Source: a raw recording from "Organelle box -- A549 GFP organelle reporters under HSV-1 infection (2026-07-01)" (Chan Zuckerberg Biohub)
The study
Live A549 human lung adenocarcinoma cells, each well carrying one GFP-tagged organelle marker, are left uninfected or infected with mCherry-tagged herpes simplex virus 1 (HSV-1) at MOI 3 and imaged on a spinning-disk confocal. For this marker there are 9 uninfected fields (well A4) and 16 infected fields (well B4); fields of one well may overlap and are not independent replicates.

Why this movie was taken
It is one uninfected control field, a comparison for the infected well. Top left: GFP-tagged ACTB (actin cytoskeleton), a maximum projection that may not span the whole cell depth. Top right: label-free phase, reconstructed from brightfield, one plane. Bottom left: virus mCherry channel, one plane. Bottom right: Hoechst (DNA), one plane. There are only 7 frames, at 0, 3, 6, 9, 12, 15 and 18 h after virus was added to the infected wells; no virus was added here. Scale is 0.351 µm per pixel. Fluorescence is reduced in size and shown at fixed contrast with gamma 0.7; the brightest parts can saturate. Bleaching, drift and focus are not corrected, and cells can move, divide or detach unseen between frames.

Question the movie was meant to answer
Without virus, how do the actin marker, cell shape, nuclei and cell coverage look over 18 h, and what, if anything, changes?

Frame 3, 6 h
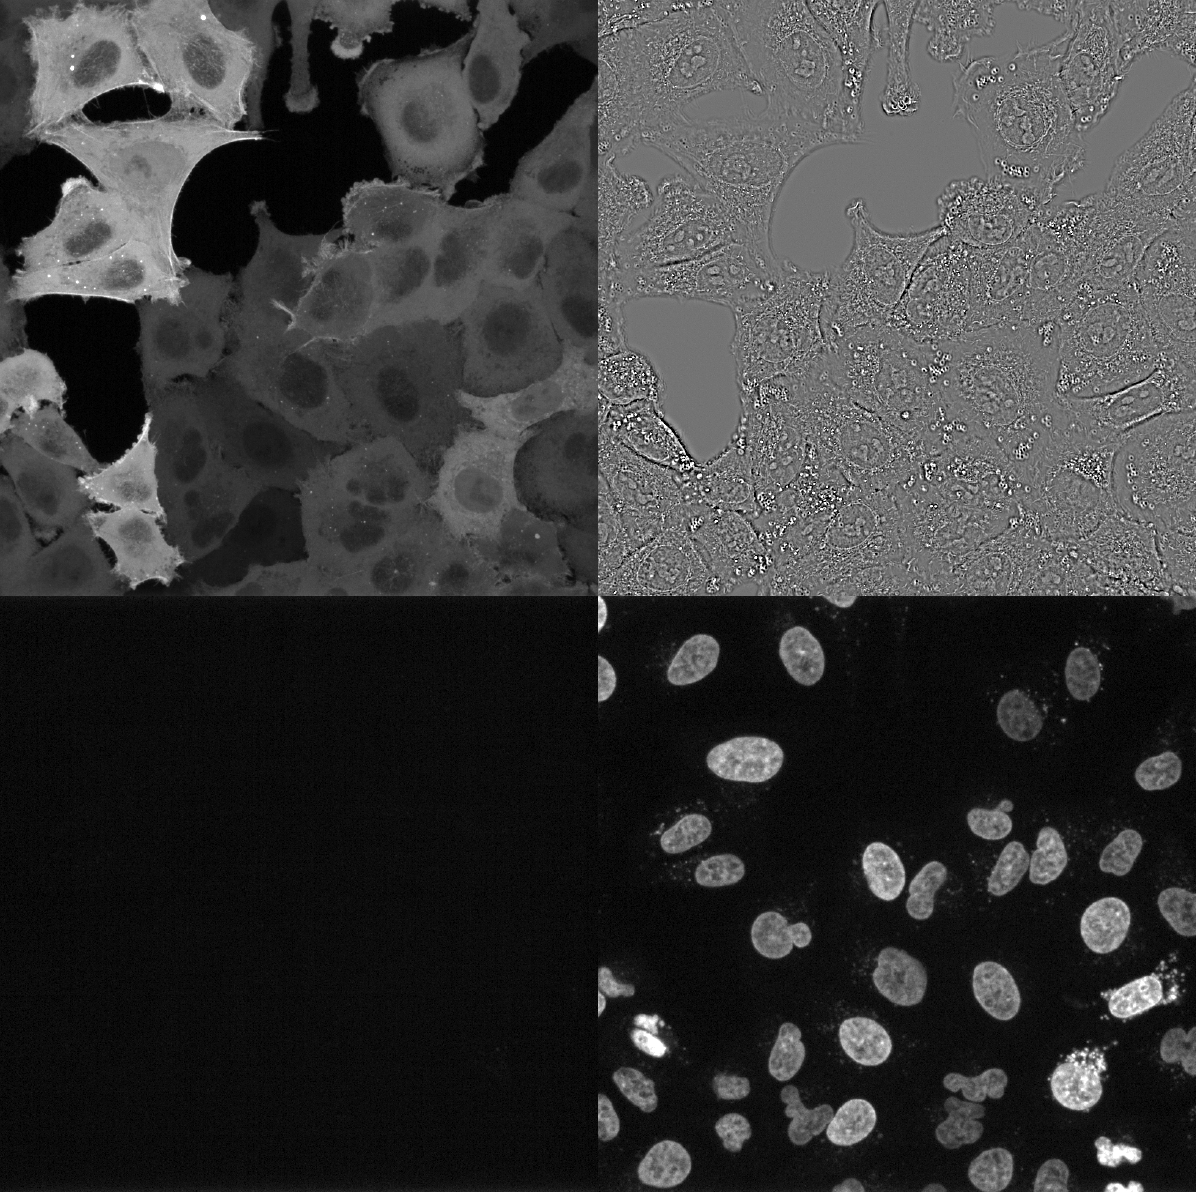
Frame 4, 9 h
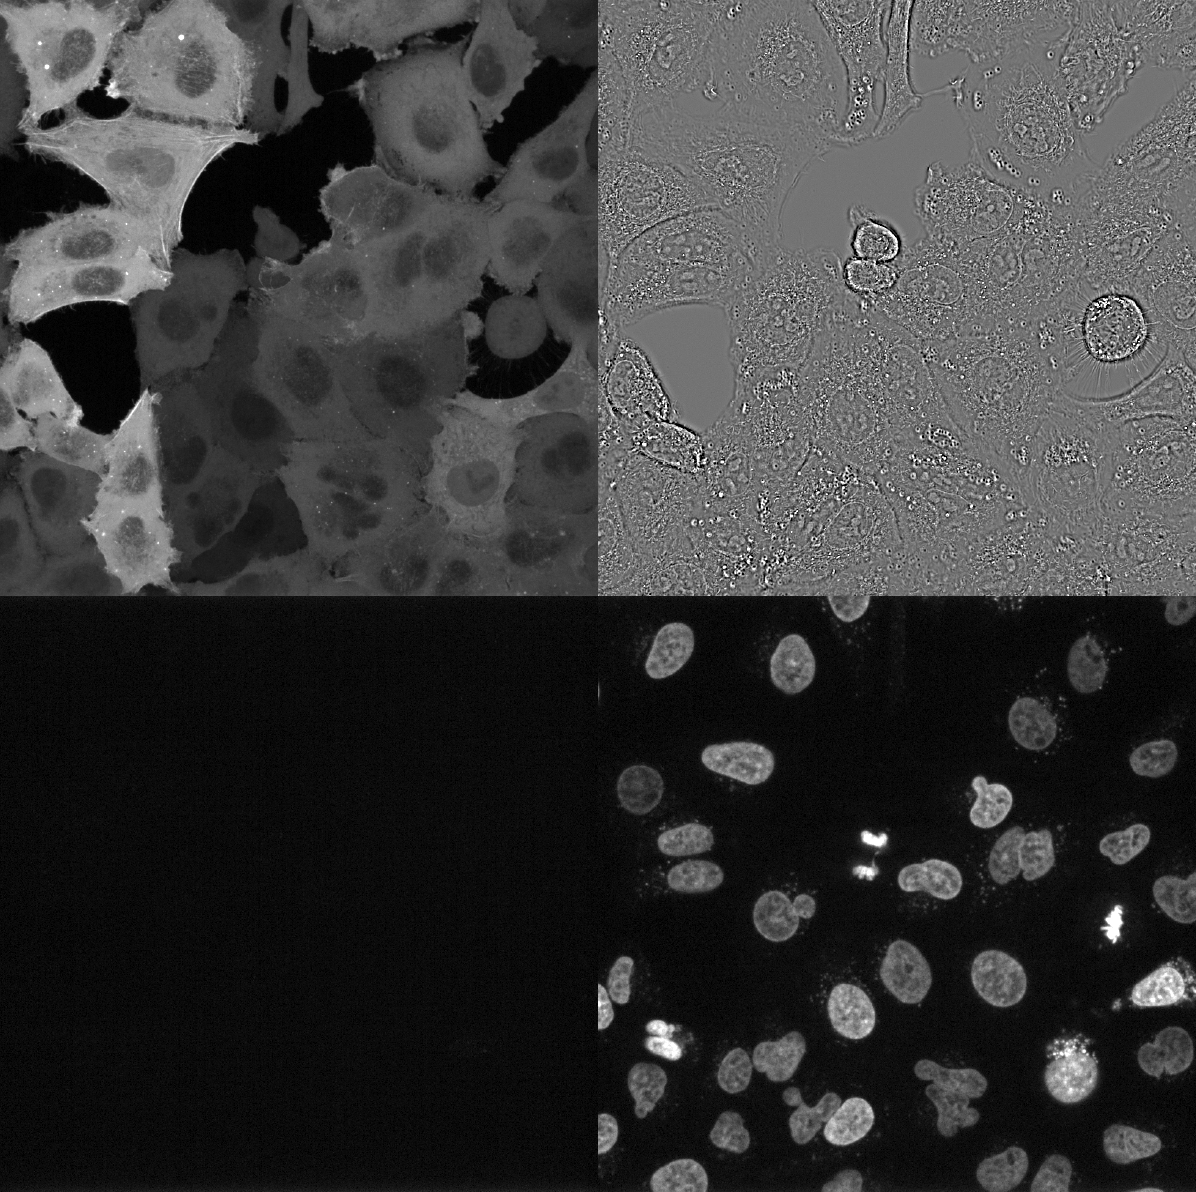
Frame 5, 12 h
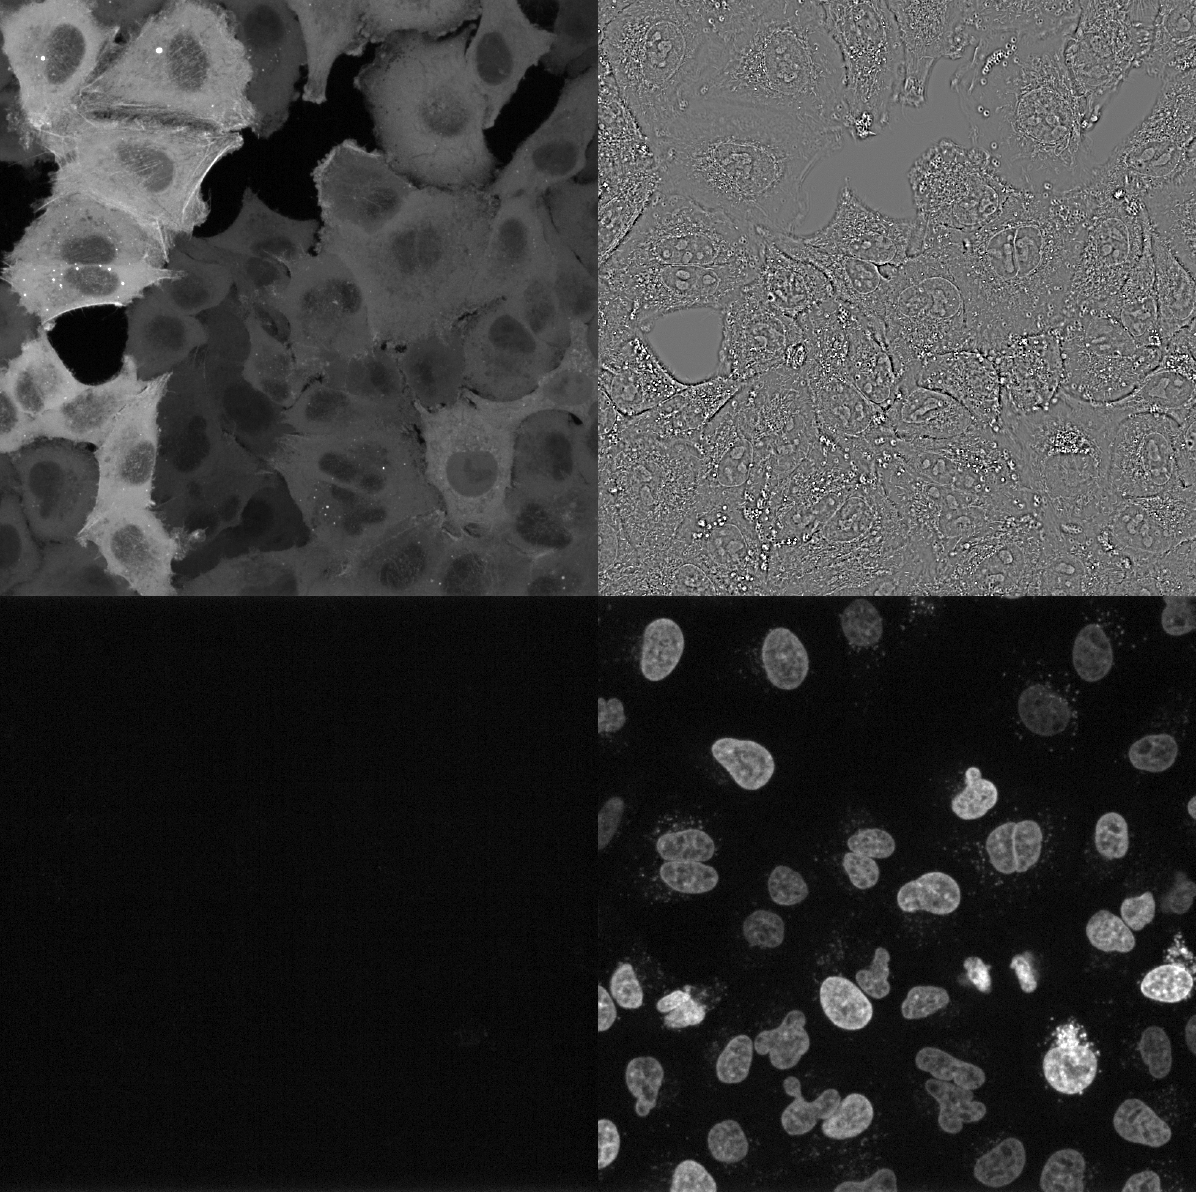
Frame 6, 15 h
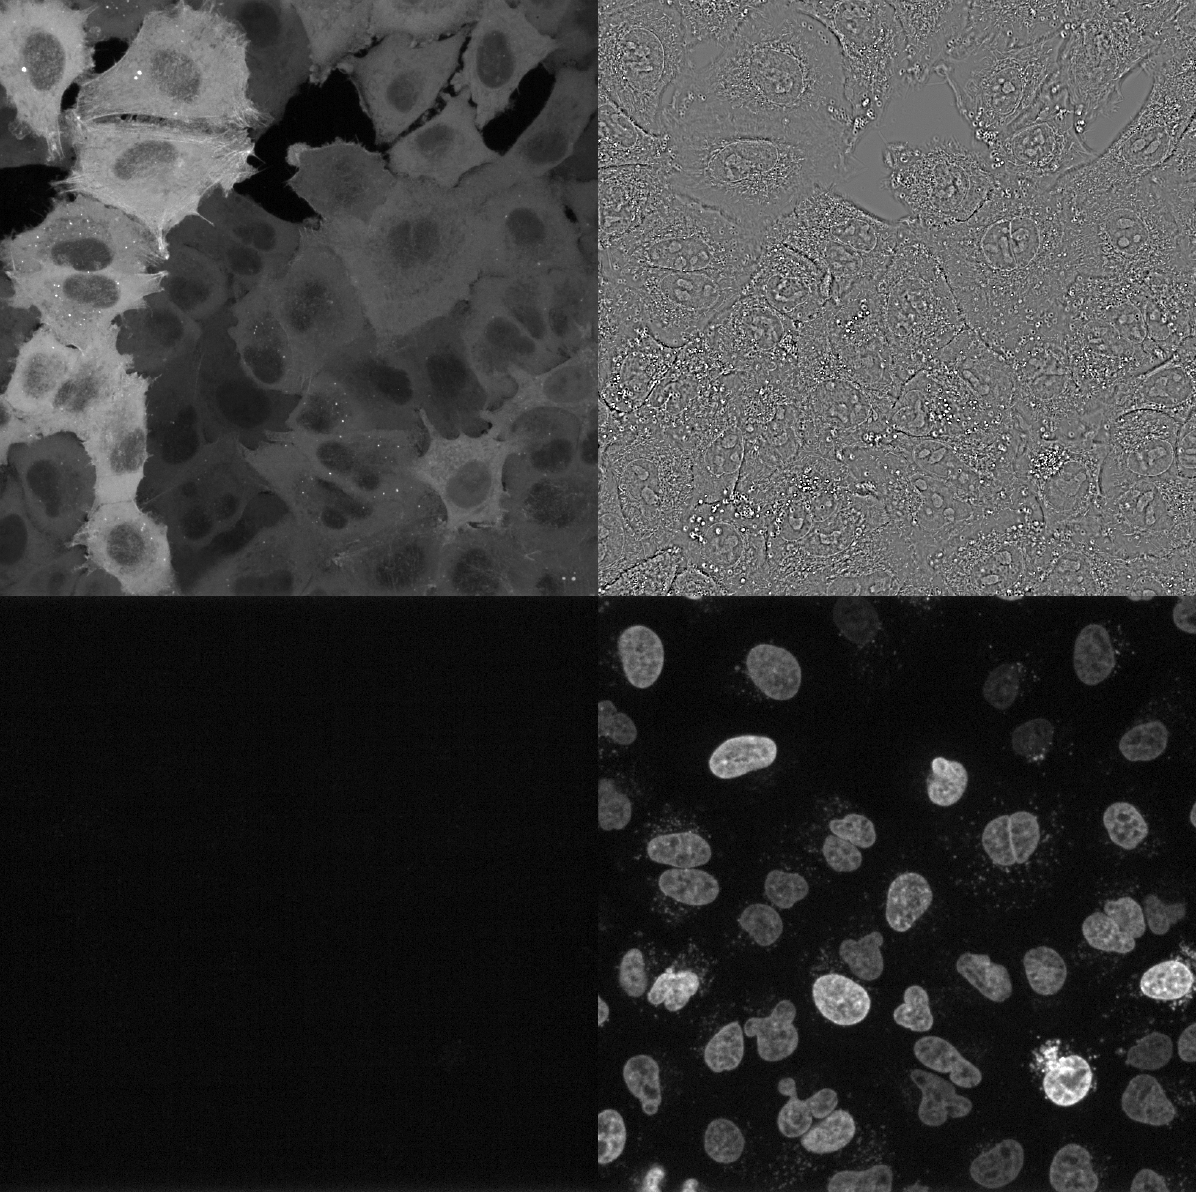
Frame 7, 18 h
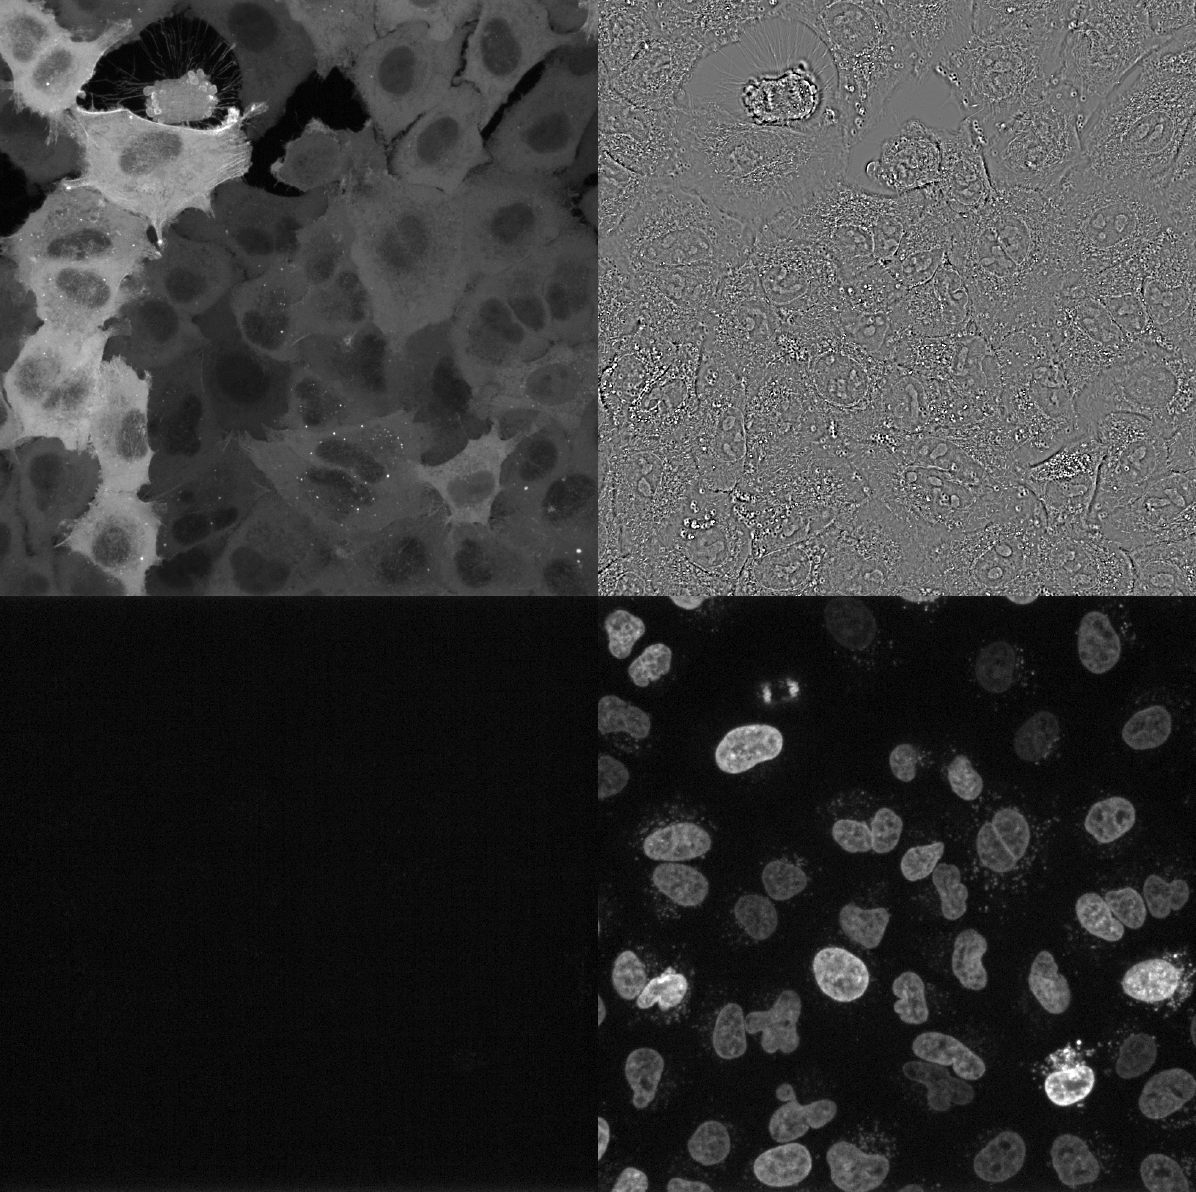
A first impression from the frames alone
A division with a probable chromatin bridge may end in furrow regression and a binucleate cell. Seen: at 9 h two rounded daughters in phase hold condensed masses joined by a thin Hoechst thread. At 12, 15 and 18 h two small nuclei at that location stay abutting or nearly touching, while many other new sister nuclei move apart. The notes called this a completed division with respread daughters. Known from other work: chromatin trapped in the midzone can delay abscission or cause furrow regression. Inference: this cell may have furrowed deeply and then become binucleate, which would give an observed origin for the binucleate-like cells in this uninfected culture. Sisters that simply stayed neighbours remain possible, because no membrane is labelled and lineage is inferred across 3 h gaps.

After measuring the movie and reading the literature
Dividing cell with DNA thread: maybe rejoined afterwards
In an uninfected culture, one cell divided with a thread of DNA stretched between its halves, and its two nuclei then stayed touching for nine hours; whether the halves merged back into one two-nucleus cell or remained two neighbouring cells cannot be settled from these images.

What cannot be settled comes first: no membrane or midbody is labelled and frames are 3 h apart, so furrow regression cannot be tested directly, and the substitute test for a border is too insensitive to show that one has gone.

The observation is sound for this one cell. At 9 h it is a deeply furrowed, rounded pair with two condensed masses joined by a thin Hoechst thread. Its weakest seven rows peak at 36-71 grey, against a median of 22 and a 99th percentile of 37 in thread-free windows of the same frame. From 12 to 18 h two similar nuclei touch, 9.7-11.6 µm apart, and move as a pair.

At 12 h a border is present on at least one side: a bright actin edge and a dark slit run into the cleft, and the phase dip is matched by only 1% of 143 random searches. The step on the other side is weaker and common by chance. The proposed refuter is thus partly met at 12 h. At 15 and 18 h no such slit is found, but the values there are ordinary for any place near a nucleus, and a step below the pair at 18 h may or may not belong to a neighbour.

One measurement favours merging. Dim Hoechst spots gather on one side of the pair at 15 and 18 h (scores 0.70, 0.61; 0.45 at 12 h), whereas sister pairs from three other divisions score 0.05-0.38. One presumed binucleate cell scores 0.62-0.80, but another scores only 0.22-0.29, so the test is not specific. Against merging, the one clear bridged division that could be followed in the other three fields ended with a visible border, and its border was faint at +3 h before it became clear at +6 h.

The imaging itself could produce a false merger: actin is a maximum projection in which overlapping cells add up, phase and Hoechst are single planes, and a bright neighbour overlaps the pair. It is unlikely to have produced the thread.

I put late regression at about 45% and two adjacent daughters at about 40%. That the thread caused anything is inference from one cell, and nothing here explains the other binucleate-like cells.

The mechanism is known. In PMC3343085 3 of 14 followed cells with induced bridges became binucleate 4.6-12.0 h after anaphase onset by furrow regression; a review says the same (PMC8699595). What remains is a possible single case in uninfected A549 cells. The record has no paper.

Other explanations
1) Two daughters that stay adjacent, with an overlapping border unseen at 15-18 h: about 40%. For: border at 12 h; abutting sisters in 3 of 3 other close pairs examined, including the bridged pair of field_A_4_6, whose phase border is faint at 15 h and strong at 18 h. Against: spots become one-sided; the 12 h slit is not found later.
2) Daughters still joined by an open canal or a bridge too fine to see: about 10%. For: published fate of bridges (PMC3343085). Against: no thread is visible after 9 h, though Hoechst in one plane would miss fine strands.
3) Thread is noise, blur or saturation: under 3%.
4) The 18 h nuclei are not the 12 h pair: under 5%; sizes and contact are continuous, but a nearby large nucleus seems to divide between 15 and 18 h.

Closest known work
Nearest: PMC3343085 (opened). Live H2B-GFP human mammary epithelial cells; after bleomycin, among 14 followed cells, 5 bridges broke, 3 cells became binucleate and 4 kept a string; binucleation came 4.6-12.0 h after anaphase onset, by furrow regression. Same: bridge, furrow, possible late merging within that time. Differs: damage-induced, other cell type, outcome seen directly. What is left as new here: at most one possible case in uninfected A549 cells.
PMC8699595 (opened): review; unresolved bridges lead to breakage or furrow regression and tetraploidy.
PMC12217976 (opened in passages): BLM-deficient cells under replication stress abandon cytokinesis and become binucleate.
PMC11090133 (opened in passages): human hepatocytes become binucleate by late furrow regression in 5-8% of M phases; no bridge mentioned in the passages read.
PMC4910772 (not opened; abstract start only): nanotube-induced binucleation by live imaging.

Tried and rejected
- Touching nuclei as proof of binucleation: rejected, other sister pairs touch too.
- Automatic border search as proof of border loss: rejected. Some presumed sisters score 0.06-0.12, like presumed binucleate cells (0.03-0.11), and random positions reach 0.11 at the median and 0.45 at the 90th percentile. The binucleate controls are themselves presumed.
- First spot zone counts: contaminated by neighbours, did not separate cases; replaced by the nearest-nucleus version, which favours merging but is not specific.
- First follow-up of control divisions used swapped x,y: discarded, redone.
- Some control lookups in a check picked wrong nuclei (o3_49, probably o4_123): not used.
- Left bright pair in the main movie: lineage and border unclear, not used as a control.

